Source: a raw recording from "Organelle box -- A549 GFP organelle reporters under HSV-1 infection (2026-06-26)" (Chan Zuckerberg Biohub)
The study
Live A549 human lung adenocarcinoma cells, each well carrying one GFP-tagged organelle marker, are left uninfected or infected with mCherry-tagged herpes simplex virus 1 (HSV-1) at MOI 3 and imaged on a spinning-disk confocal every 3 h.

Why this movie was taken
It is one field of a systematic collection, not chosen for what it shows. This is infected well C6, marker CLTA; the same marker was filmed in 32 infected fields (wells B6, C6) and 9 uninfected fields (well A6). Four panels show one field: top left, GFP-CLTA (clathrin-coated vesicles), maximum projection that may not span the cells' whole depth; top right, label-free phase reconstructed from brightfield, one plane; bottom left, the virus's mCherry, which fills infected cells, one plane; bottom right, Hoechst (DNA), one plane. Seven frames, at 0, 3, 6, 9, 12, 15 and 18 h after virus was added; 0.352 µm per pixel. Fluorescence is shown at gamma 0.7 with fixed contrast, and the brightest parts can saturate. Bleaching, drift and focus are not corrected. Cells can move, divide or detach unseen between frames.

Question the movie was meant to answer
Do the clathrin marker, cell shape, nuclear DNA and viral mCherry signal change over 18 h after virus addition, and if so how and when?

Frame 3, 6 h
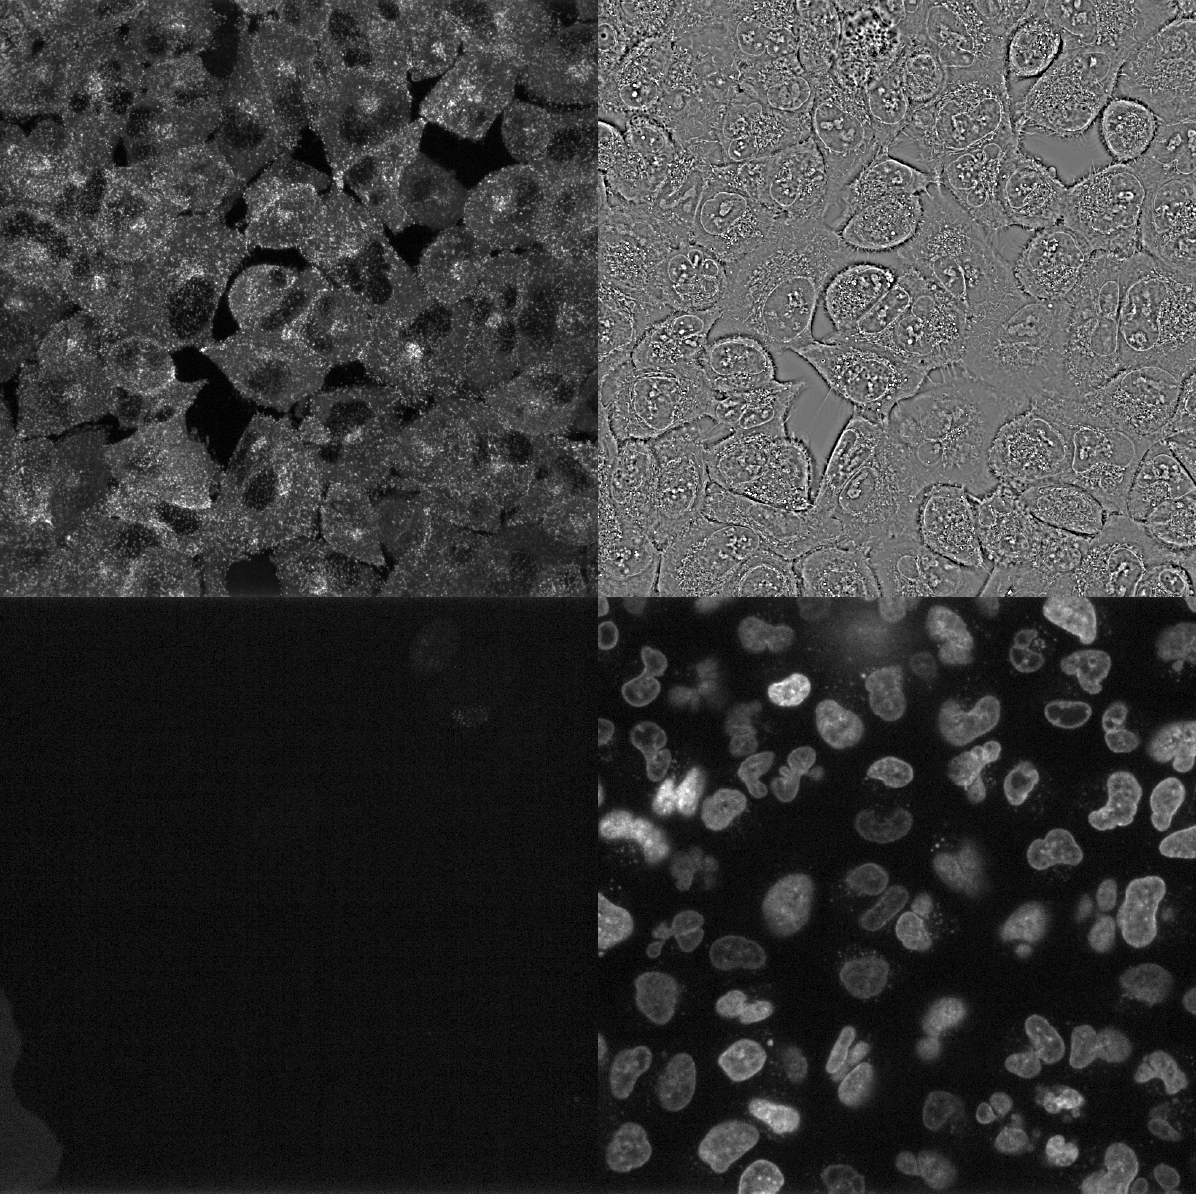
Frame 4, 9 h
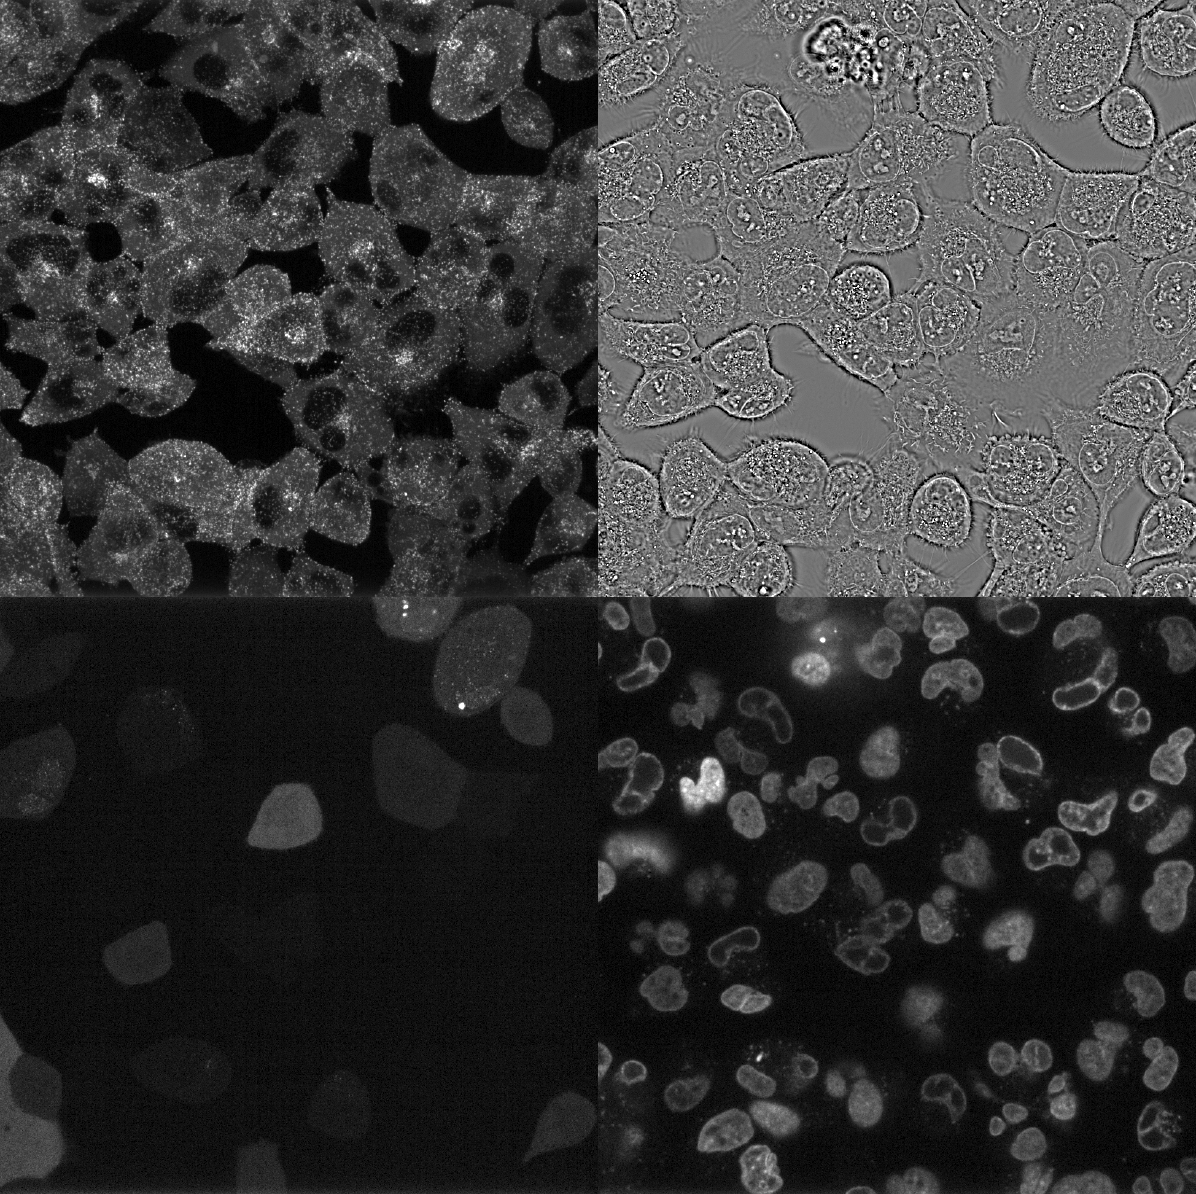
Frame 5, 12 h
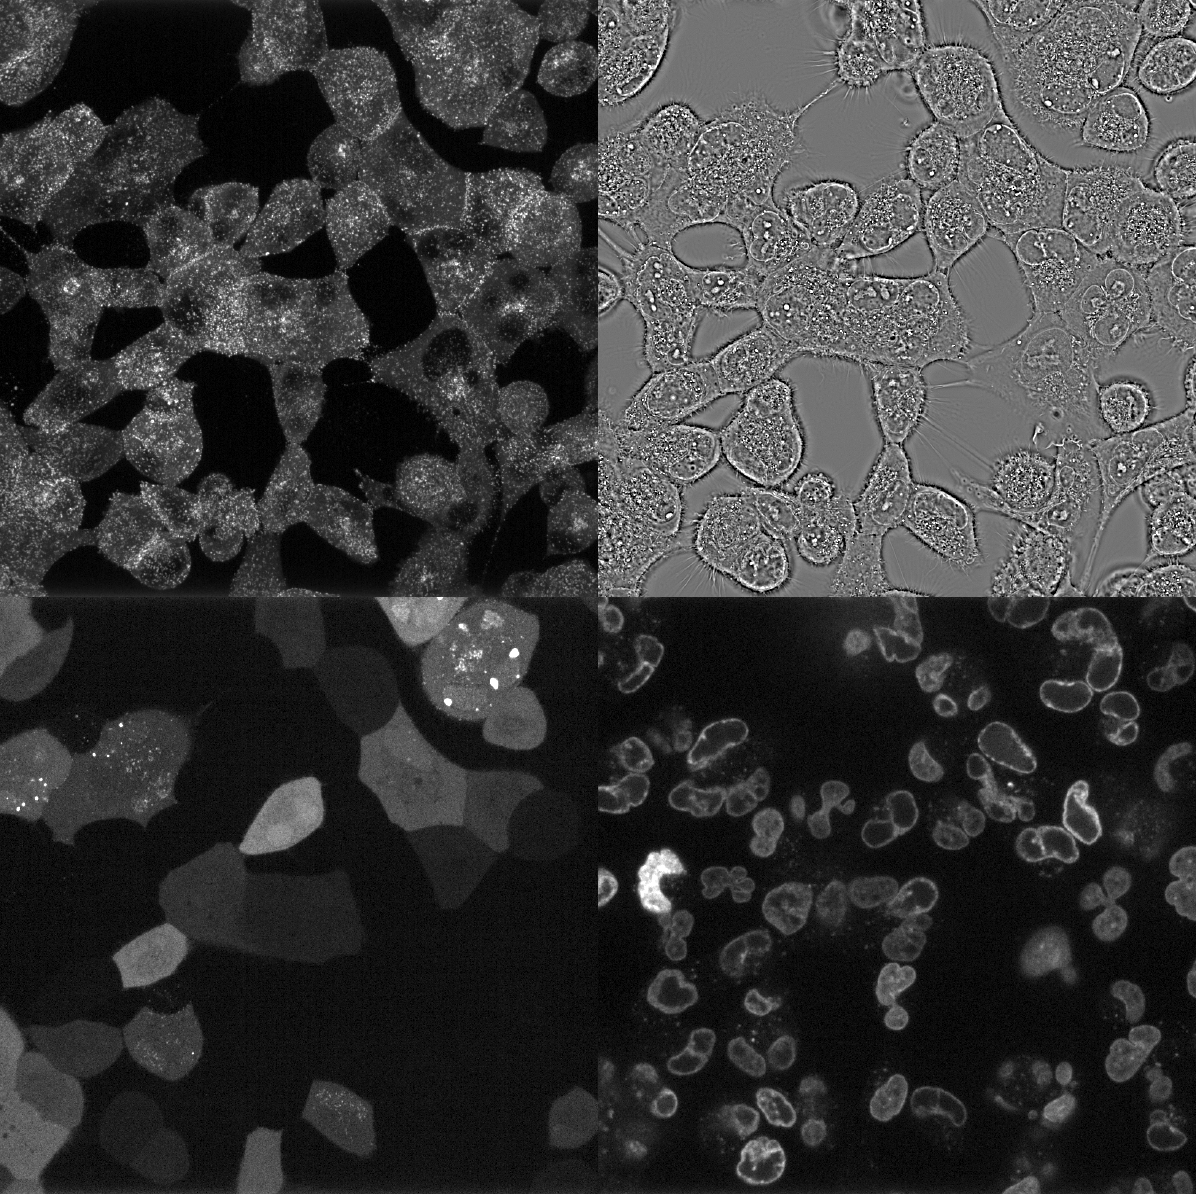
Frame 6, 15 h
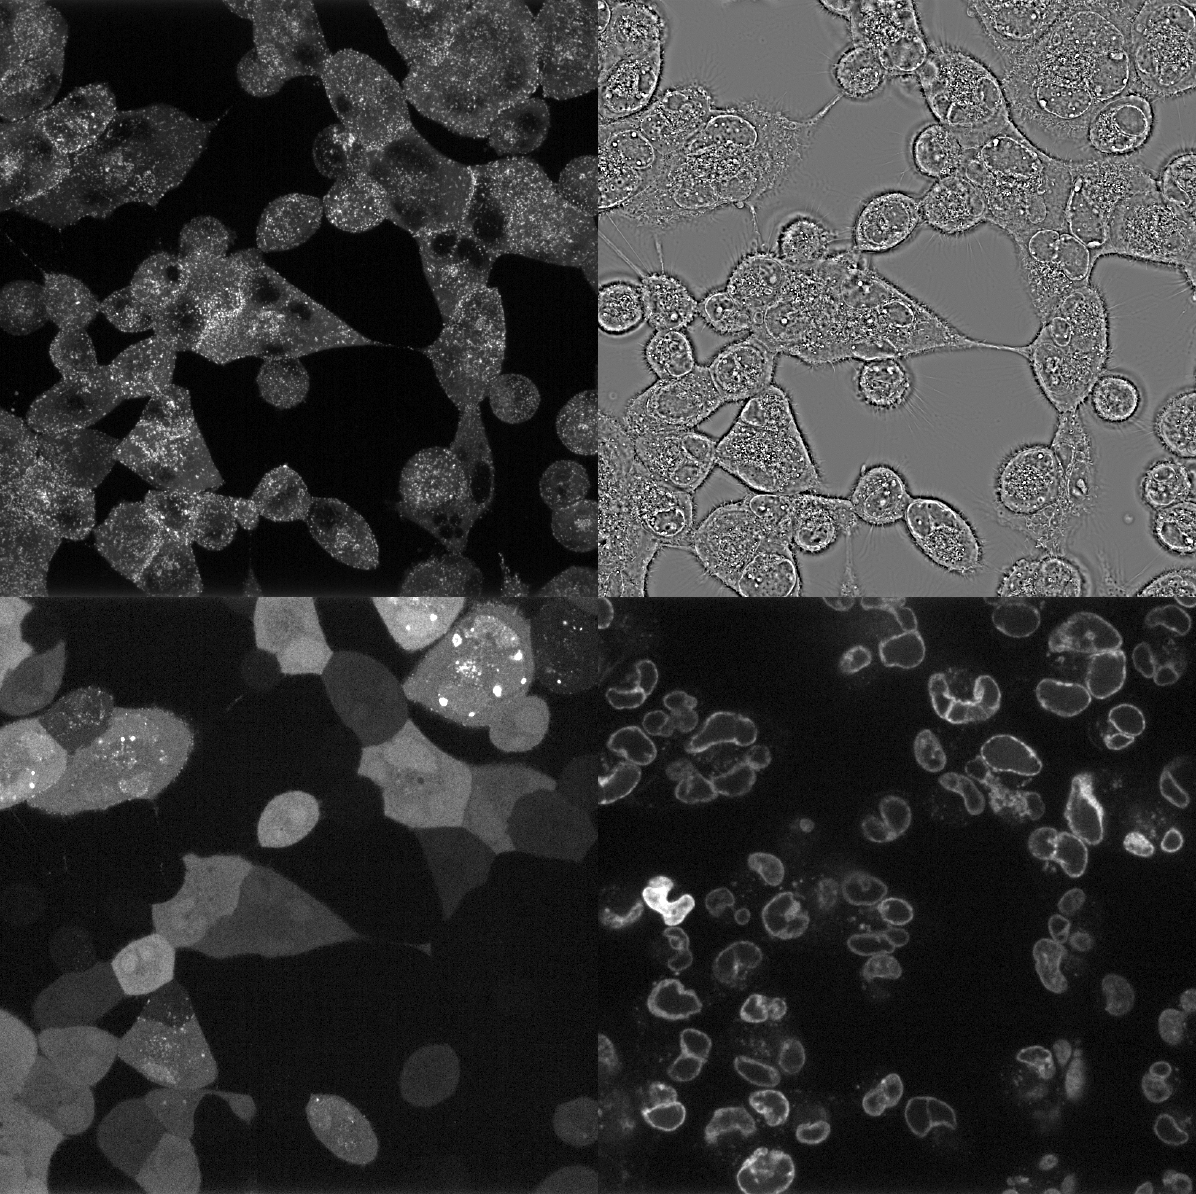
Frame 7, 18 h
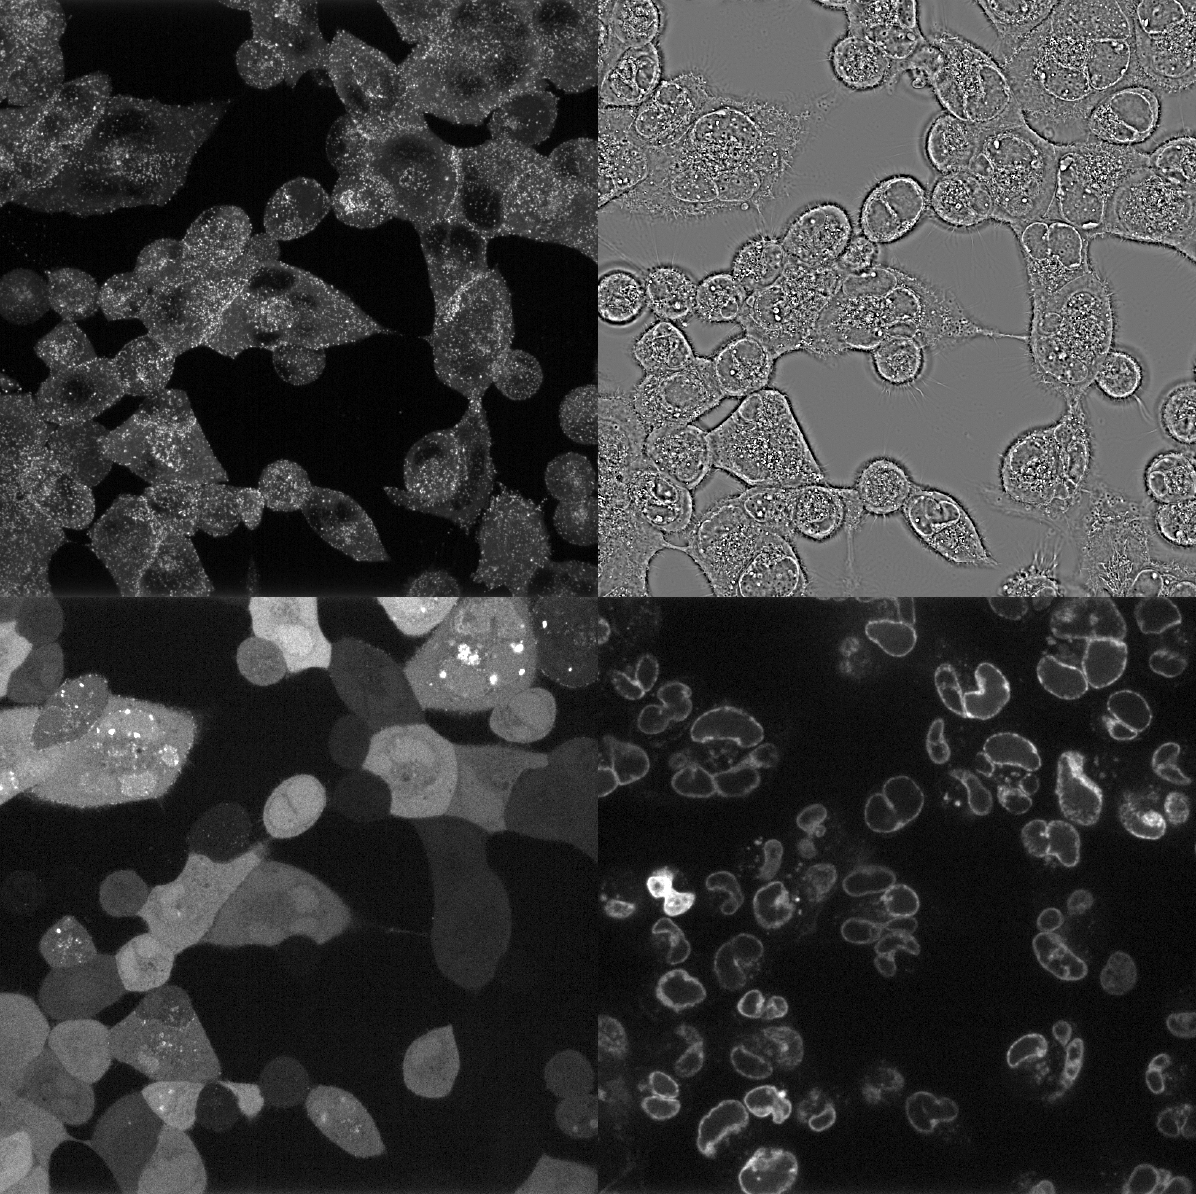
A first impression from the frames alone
Viral mCherry forms large nuclear granules in only a few cells, early and out of step with diffuse reporter. Seen: intense mCherry granules appear by 9 h in the multinucleate cell while its diffuse mCherry is still modest. They become large by 12 h, the biggest inside nuclei against the chromatin rim, with a cloud of smaller ones in the cytoplasm its nuclei surround. Many equally bright or brighter infected cells stay smooth. In the upper-left large cell, granules are clear at 12 h and the diffuse signal rises strongly only by 15-18 h. Granules therefore do not simply follow total reporter. Known: some tagged HSV-1 capsid proteins form nuclear aggregates, but the product tagged here is not stated. Inference: these cells may differ in viral genome dose, viral protein balance or nuclear state, and cell size or multinuclearity may favour the granules.

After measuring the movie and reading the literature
Viral red clumps form in some infected cells
In four filmed fields of herpes-infected lung cells, the virus's red label gathers into bright clumps in about a third of labelled regions while equally bright neighbours have few or none; the nuclear ones resemble the known clumping of tagged herpes capsid proteins, but the record does not say what was tagged.

Herpes simplex virus builds capsids in the nucleus, and tagged capsid proteins are known to clump there. The first reader saw bright viral mCherry granules in a multinucleate cell and a few others while equally bright cells stayed smooth. The cause cannot be tested here: the construct is unnamed and no stains, 3D mCherry or EM exist.

The granules are real. The same detector finds none in 14 frames of two uninfected fields and 0-2 per infected field at 0-3 h. mCherry is a single plane, so projection did not make them, though one plane can miss granules and make cells look smooth.

In the upper-right cell they start earlier than reported: about eight fine nuclear puncta at 6 h with barely detectable diffuse signal, a rim body at 9 h, several by 12 h. The upper-left cell has weak nuclear granules at 9 h before its diffuse signal climbs. A third traced cell, in another well, did the reverse, and at 9 h only 1 of 4 of the dimmest regions was granular. Early onset therefore holds for two of three cells, not in general.

Granules do not simply follow total reporter: 46 of 143 regions in four infected fields hold three or more at 18 h, at the same median diffuse signal as the rest. A stricter but edge-prone count gave 23 of 143. 'Only a few cells' is thus too strong. So is 'nuclear': 43% of all granules are in the nuclear mask, about what nuclear area predicts; only large ones are modestly enriched, 123 of 223. No general rim preference was found. Larger regions are more often granular, but density does not rise with size, so multinuclearity is weakly supported.

Large bright nuclear granules tend to lie on dense bodies in phase (mean rank 0.76, n=76, against 0.59 for the others). Aggregates fit this, but nucleolar remnants are also dense.

The best explanation, for the large nuclear granules only, is a viral structural fusion, probably capsid-related, forming aggregates; about 50%, inferred. VP26 fusions in HSV-1 do this in a growing subset of cells depending on tag and cell type (PMC3432071), and mCherry-VP26 was scored for it in pseudorabies virus. Diffuse mCherry in every positive cell argues for some soluble product, so a mixed or cleaved reporter is a serious rival. Cytoplasmic clusters may be lysosomal.

What is left as new is the live contrast between granular and smooth cells at matched diffuse signal, with an unnamed construct: a new case of a known kind.

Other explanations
1. MIXED VIRUS POPULATION OR CLEAVED FUSION (some genomes or products aggregate, others are free mCherry). For: same diffuse level in both classes. Against: a B6_15 cell goes from smooth to granular, so classes are not fixed. About 20%; can combine with the main one.

2. FREE mCHERRY CONCENTRATING IN VIRUS-INDUCED INCLUSIONS OR NUCLEOLAR REMNANTS. For: large nuclear granules are dense in phase, as are nucleoli, visible in the UR nuclei at 3-6 h. Against: puncta at barely detectable diffuse signal in two cells. About 18%.

3. LYSOSOMAL OR AUTOPHAGIC mCHERRY. Fits cytoplasmic clusters (about 40% for those); does not fit granules within the Hoechst rim (about 5%). No marker to test it.

4. AUTOFLUORESCENCE, NOISE: rejected by controls. Bleed-through from GFP: rejected, since uninfected cells carry the same GFP marker.

5. IMAGING OR DISPLAY: mCherry is one plane, so the projection cannot have made the granules, but a plane can miss them and inflate 'smooth'. Downsizing blurs, it does not create, granules; gamma and saturation hide the true peak ratio. 3 h steps hide onset.

6. BRIGHTNESS ONLY: not supported.

7. MULTINUCLEARITY OR SIZE: larger regions are more often granular, but density does not rise with size and some very large multinucleate cells stay nearly smooth.

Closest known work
Nearest: PMC3432071 (opened in part), HSV-1 VP26 fusions. Same: large nuclear aggregates in a subset of cells, rising with time (GFPVP26: 25% of nuclei at 6 h, 70% by 10 h; untagged virus: first ones in a few cells at 12 h), depending on tag and cell type. Different: known construct, fixed Vero cells for the counts, no A549, no diffuse reporter followed in the same cell. Left as new: only the side-by-side granular and smooth cells at matched diffuse signal, live, with this unnamed construct.

PMC4664988 (opened in part): review with PRV data; mCherry-VP26 among fusions scored for nuclear assemblons at 6 h in PtK2 cells; aggregates also known in untagged virus. Different virus, scored per virus.

PMC7948757 (opened in part): eYFP-ICP0/gC-mCherry HSV-1, live; gC-mCherry is juxtanuclear, a lead for the cytoplasmic clusters only.

PMC3116869 (search opening only): VP26-mRFP collects in PRV-infected nuclei; a separate dTomato reporter fills cells.

PMC10374626 and PMC6570482 (not opened): HSV-1 single-cell heterogeneity.

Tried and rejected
Against the reading: nuclear enrichment of all granules weak; no pooled rim enrichment; size effect not matched by density; dimmest regions not preferentially granular at 9 h (1 of 4); one of three traced cells becomes granular only after diffuse signal rises; pooled phase overlap weak by field (0.57-0.66), stronger only for large granules.

Methods rejected: first segmentation split cells; the second merges some and was kept with that caveat. Early detectors picked up noise and cell edges; replaced by a top-hat detector. A first trace window missed the UR 9 h granule (corrected in 35). GFP-CLTA at mCherry spots was slightly above shifted positions, within scatter; no claim. Searches did not find this contrast for mCherry HSV-1 in A549.

